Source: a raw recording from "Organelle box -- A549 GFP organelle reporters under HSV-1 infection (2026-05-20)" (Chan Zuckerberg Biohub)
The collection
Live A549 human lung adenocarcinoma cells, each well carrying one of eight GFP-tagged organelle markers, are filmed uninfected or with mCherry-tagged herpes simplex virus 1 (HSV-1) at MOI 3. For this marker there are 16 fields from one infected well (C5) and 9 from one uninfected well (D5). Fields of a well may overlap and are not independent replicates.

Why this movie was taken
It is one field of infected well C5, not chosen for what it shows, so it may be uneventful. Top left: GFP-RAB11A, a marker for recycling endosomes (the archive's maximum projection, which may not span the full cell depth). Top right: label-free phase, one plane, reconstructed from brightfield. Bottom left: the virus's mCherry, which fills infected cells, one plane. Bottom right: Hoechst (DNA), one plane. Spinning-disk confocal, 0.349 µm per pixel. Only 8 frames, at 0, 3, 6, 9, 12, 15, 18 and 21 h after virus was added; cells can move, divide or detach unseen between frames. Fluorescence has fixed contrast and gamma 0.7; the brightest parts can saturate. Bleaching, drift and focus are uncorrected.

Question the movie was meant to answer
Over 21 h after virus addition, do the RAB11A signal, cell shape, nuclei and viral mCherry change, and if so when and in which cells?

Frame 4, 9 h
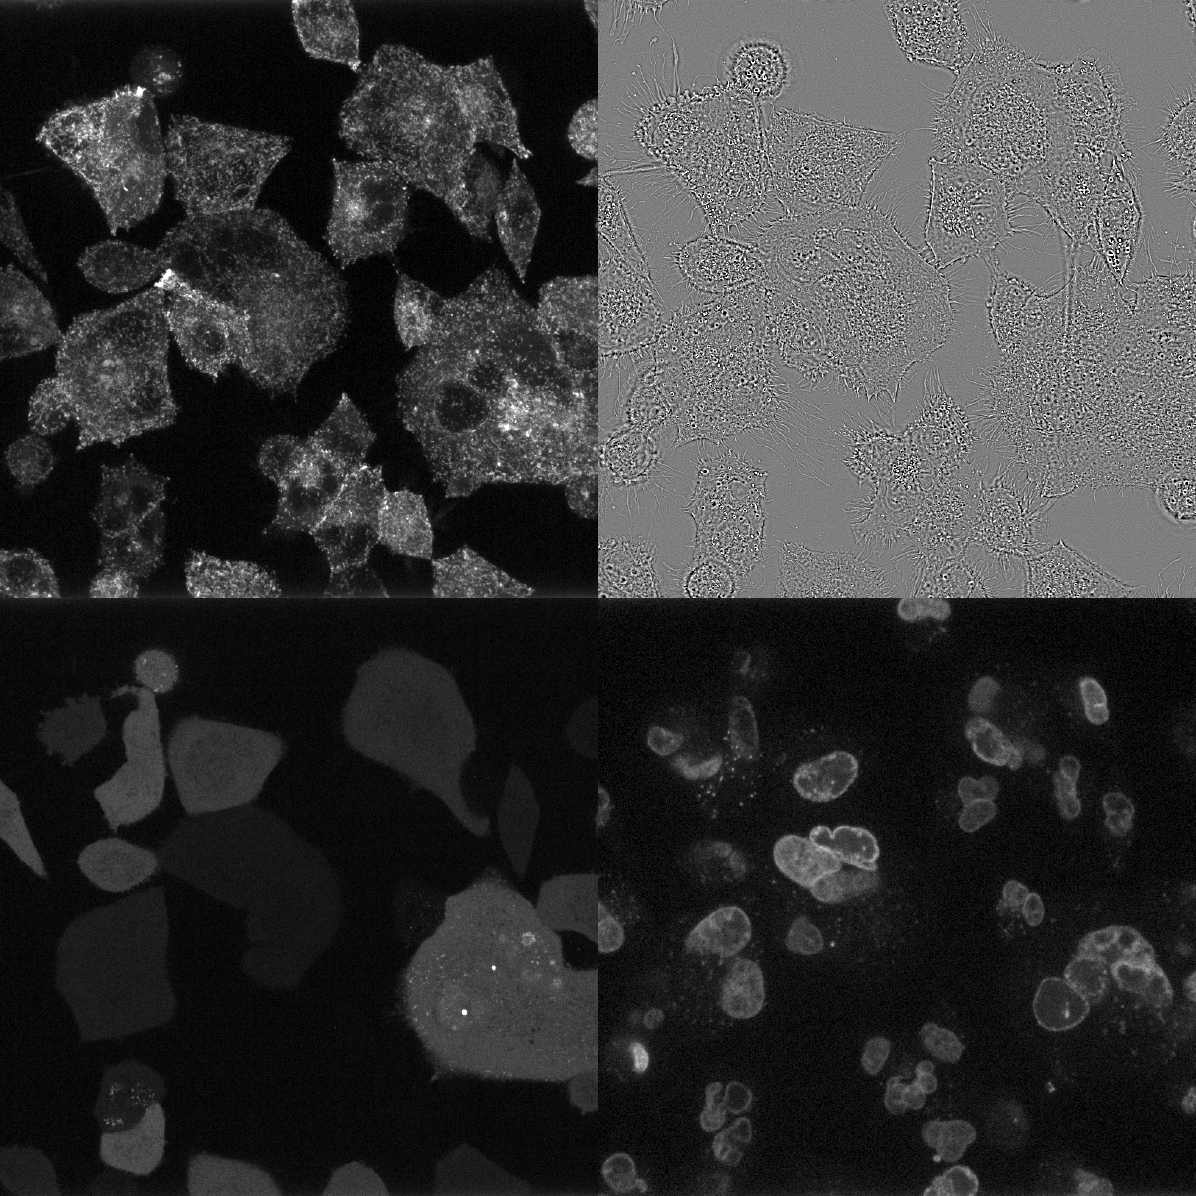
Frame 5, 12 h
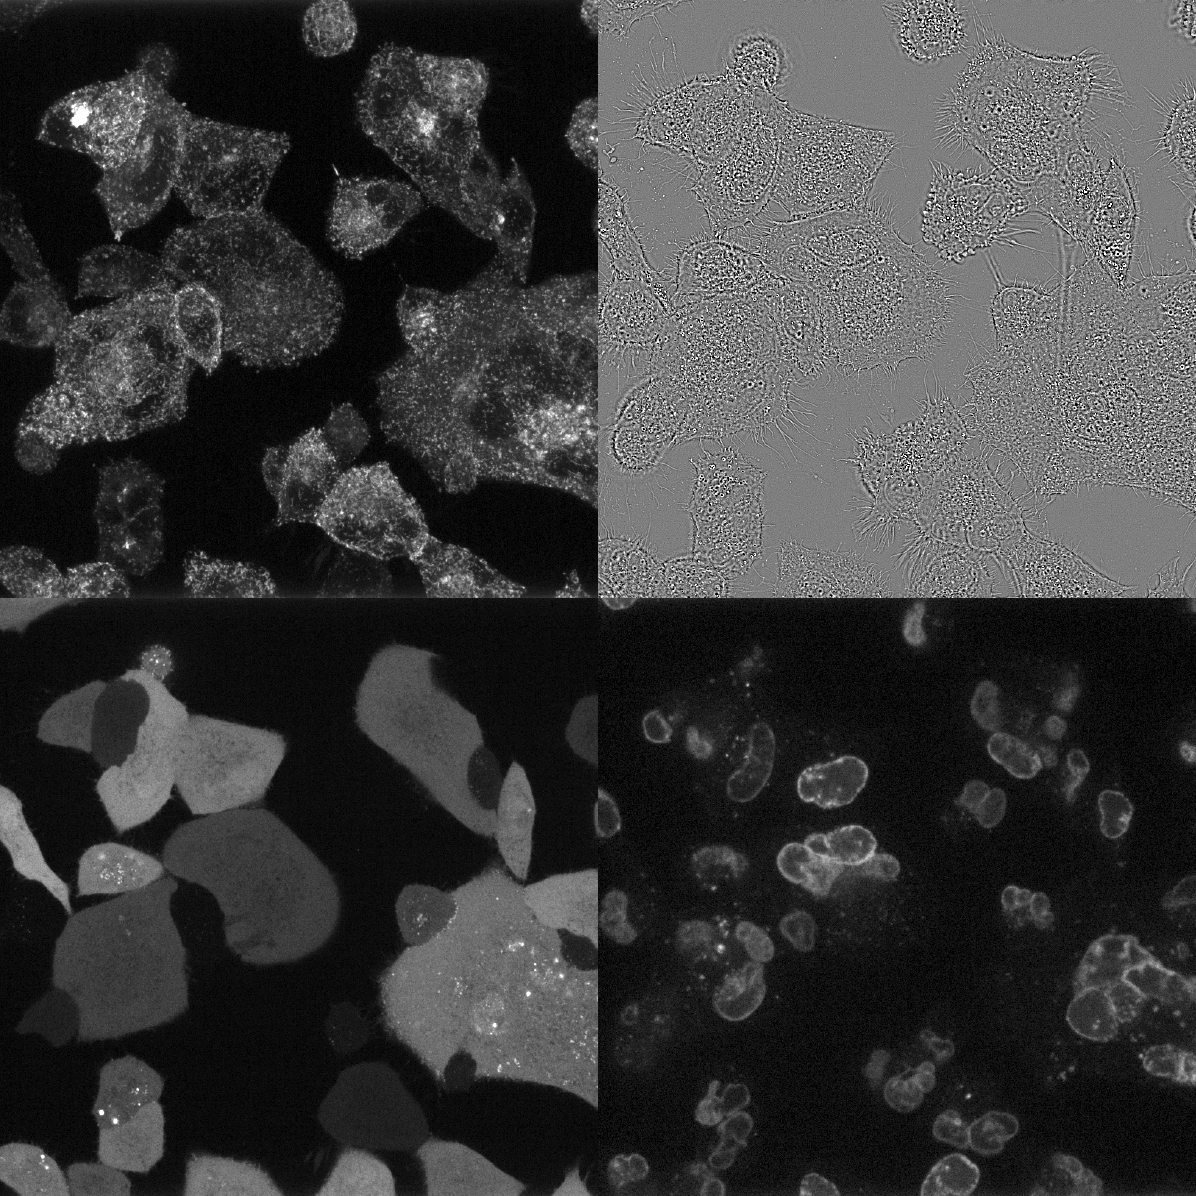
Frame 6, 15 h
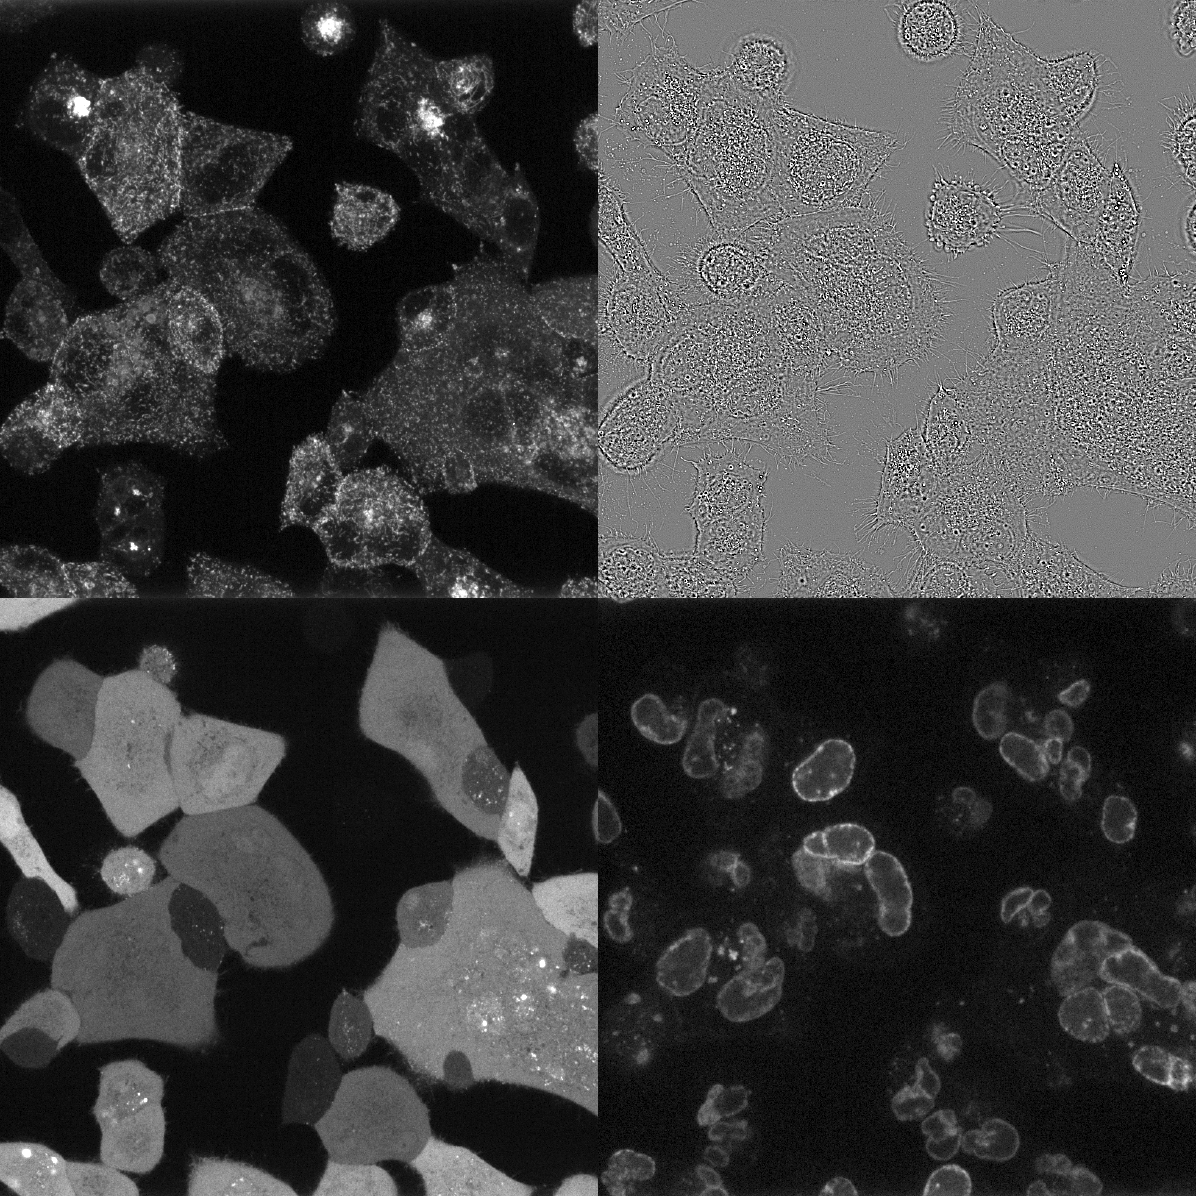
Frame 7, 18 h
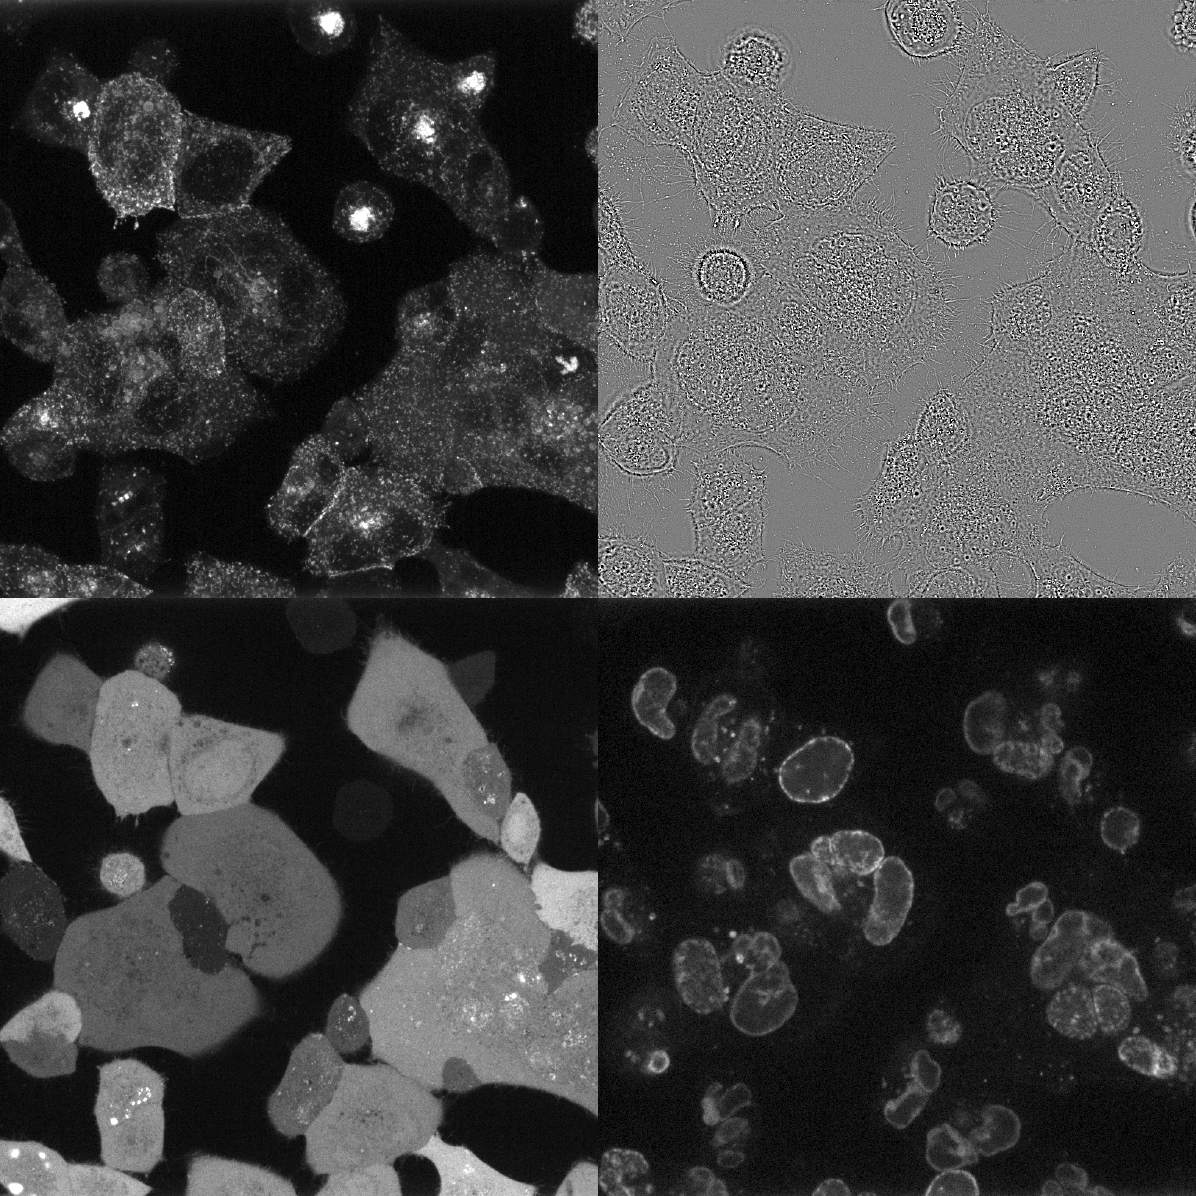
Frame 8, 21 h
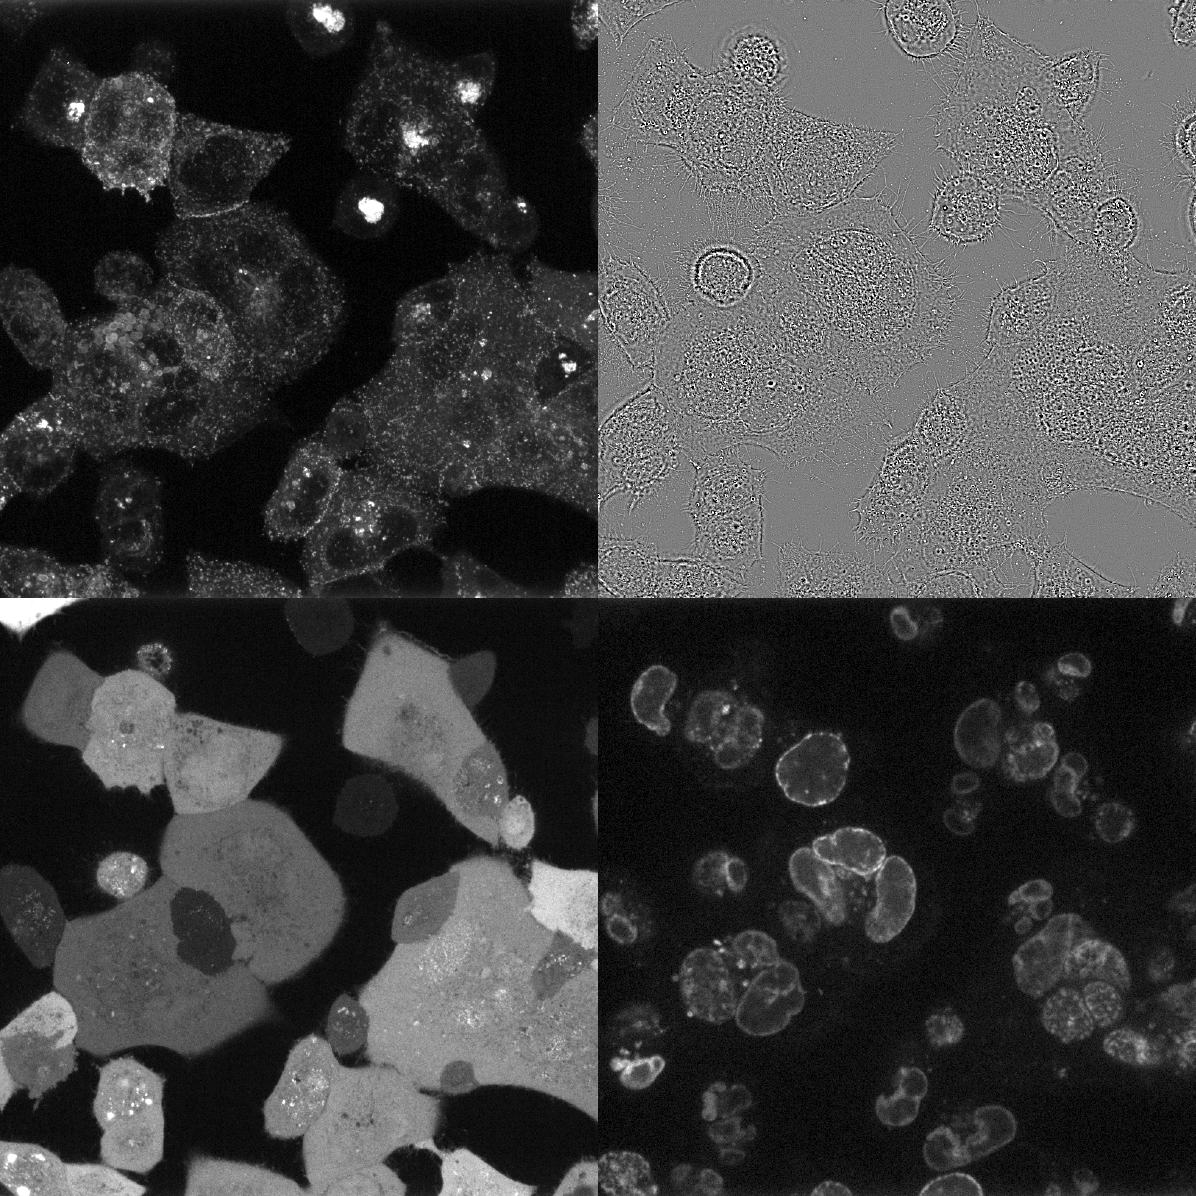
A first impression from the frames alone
RAB11A collapses into one intense mass mainly in the dimmest, latest-expressing cells. Seen in frames: by 18-21 h most of the brightest RAB11A masses lie in cells with low mCherry. The strongly expressing fused cell of the upper-left group and the main syncytia keep puncta, bodies or cortical signal. In the former square cell the mass appears within one 3 h interval of the first faint mCherry and outlasts partial respreading. The upper-right cell is a brighter exception. Established: RAB11 membrane gathers at the centrosome when inward dynein transport exceeds outward recycling. Inference: collapse may belong to a slow, restricted or secondary infection, or to cells sensing infection, while efficient early infection uses up or scatters the compartment. An inverse relation to viral reporter is not what simple dose-dependent damage predicts. High starting GFP-RAB11A or small cell size could also explain it.

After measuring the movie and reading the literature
Recycling endosomes clump in some herpes-infected cells
In about a quarter of the herpes-infected lung cells that could be followed, the recycling compartment gathered into a bright clump after the viral reporter appeared, but over four fields the clumps were not commoner in dim cells, so the proposed link with weak infection does not hold generally.

Late in this HSV-1 film some A549 cells lose their scattered recycling endosomes and show a dense ball of RAB11A. The balls are real; the rule that they favour the dimmest cells is not. In five main-field cells the local peak jumps between frames, for example 83 to 247 from 15 to 18 h in the former square cell. In four of the five, total GFP in the drawn window falls or is flat at that step, as redistribution would give; in the upper-right fused cell it rises, in a window that changed size.

The decisive test is the other fields, and it goes against the first reader. Over four infected fields, compactness is unrelated or weakly positively related to mCherry. Outside the main field the dimmest third held no mass at 21 h (0/25), against 3/26 and 3/24. In the main field alone the dim cells do lead (4/7, 2/6, 2/7).

I then followed 73 infected segments by overlap. Nineteen formed a mass, not counting one merging artefact. Cells whose mCherry appeared at 15-18 h did so in 4/8, earlier ones in 15/65: a hint for the late-expression half of the claim, but three of the four are in the main field. The five main-field cells condense 0 to 6-9 h after onset, which first suggested a regular early stage. The wider tracking does not bear that out: delays run from none to at least 12 h, 54/73 never show a mass, and dim cells elsewhere lack one. Several masses disperse later, while two last 9 h.

GFP level contributes. Before any mass, future mass cells were brighter (median 42 v 28), and the brightest quarter gave 7/17 against 6/47 of the rest after removing the artefact. It is not sufficient: ten of those seventeen had none, and an equally bright uninfected field had none above contrast 150 from 6 h on, though it had such patches at 0-3 h.

Imaging limits matter. GFP is a maximum projection and mCherry one plane, so depth could exaggerate a mass or dim a cell. Two cells were already rounded or retracted one frame earlier without a mass, which argues against shape or projection alone.

No paper comes with the record. The nearest opened result shows RAB4A and EEA1 endosomes gathering beside the nucleus during HSV-1 infection and respreading late; its text does not mention Rab11. RAB11A gathering in some A549 cells is a new case of that kind. Cause, centrosome position, dynein and restricted infection are untested.

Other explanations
1. Slow, restricted or sensing infection causes collapse (first reader): about 10%. For: round and square cells stay near mCherry 12 at 21 h with very tight masses; late-onset 4/8 v 15/65. Against: 0/25 dim segments in other fields; UL and UR collapse at mCherry 39-69.
2. A regular early stage common to all cells, with late cells caught in it: about 15%. For: the five main cells' short delays; published stage order. Against: 54/73 without a mass, variable delay, 0/25.
3. GFP-RAB11A level alone: about 15%. For: the GFP enrichment above. Against: 10 of the 17 brightest-quarter cells have none; D5_1, equally bright at 0 h (40.7 v 39.3), has none >150 from 6 h on, though bright patches at 0-3 h.
4. Rounding, thickness, projection, saturation or focus: about 10%. A maximum projection can bring separate depths together and may miss depth; mCherry and Hoechst are one plane, so dim may be partly focus. Against: round and square cells are already rounded or retracted at 12 and 15 h without a mass, and UR has a mass while spread. Control rounded cells were looked at but not counted.

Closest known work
PMC7948757 (opened) is nearest: dual-reporter HSV-1 in human fibroblasts; early endosomes (EEA1, mIFP-Rab4a) move beside the nucleus at stage 2, concentrate at the assembly compartment at stage 3 and respread at stage 4. Same: infection-linked gathering, with later respreading. Differs: a search of its text for Rab11 or recycling endosome found nothing; stage series, not one tight mass in a minority. Left as new: RAB11A, A549 cells, tight mass, no inverse relation to reporter.
PMC11265375 (opened): single dynein-dependent perinuclear assembly compartment in neuronal cells, dispersed sites in epithelial cells; not RAB11A in passages read.
PMC8262985 (opened): recycling membranes and Rab11 needed for HSV-1 envelopment; siRNA of some factors concentrates transferrin receptor beside the nucleus; not an infection time course.
PMC6570482 (opened): antiviral response confined to rare abortively infected cells; no organelles in passages read.
PMC9124743 (not opened): Rab11 endosomes in coronavirus egress.

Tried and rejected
Needed tests: (a) pooled mCherry relation, run, came out against; (b) alignment to onset, run by segment overlap, delay variable; (c) GFP matching, run only as rank control and pre-mass comparison; (d) controls, 2 of 9 fields; (e) centrosome, late-gene, transferrin and dynein tests cannot be run on these data.
Segmentation is approximate: it merged the UL cell at 21 h and joins touching cells of like brightness; 73 segments are those trackable by overlap, so fast-moving cells are missing. A simple bright threshold flags many early cells; the background-subtracted detector finds all five masses but also patches >150 before reporter onset (main 0 and 6 h, another infected field 196 at 3 h, control 168-172), so it is not specific before 6 h. Hoechst grains often lie in or beside the mass (a check picture) and are brighter inside at 18 h in square (24.1 v 11.3) and small (22.0 v 10.0) cells, but not in UL or in the round cell after 15 h. One script failed on syntax. One infected well, fields may overlap: p values are descriptive. 12 infected and 7 uninfected fields not opened.

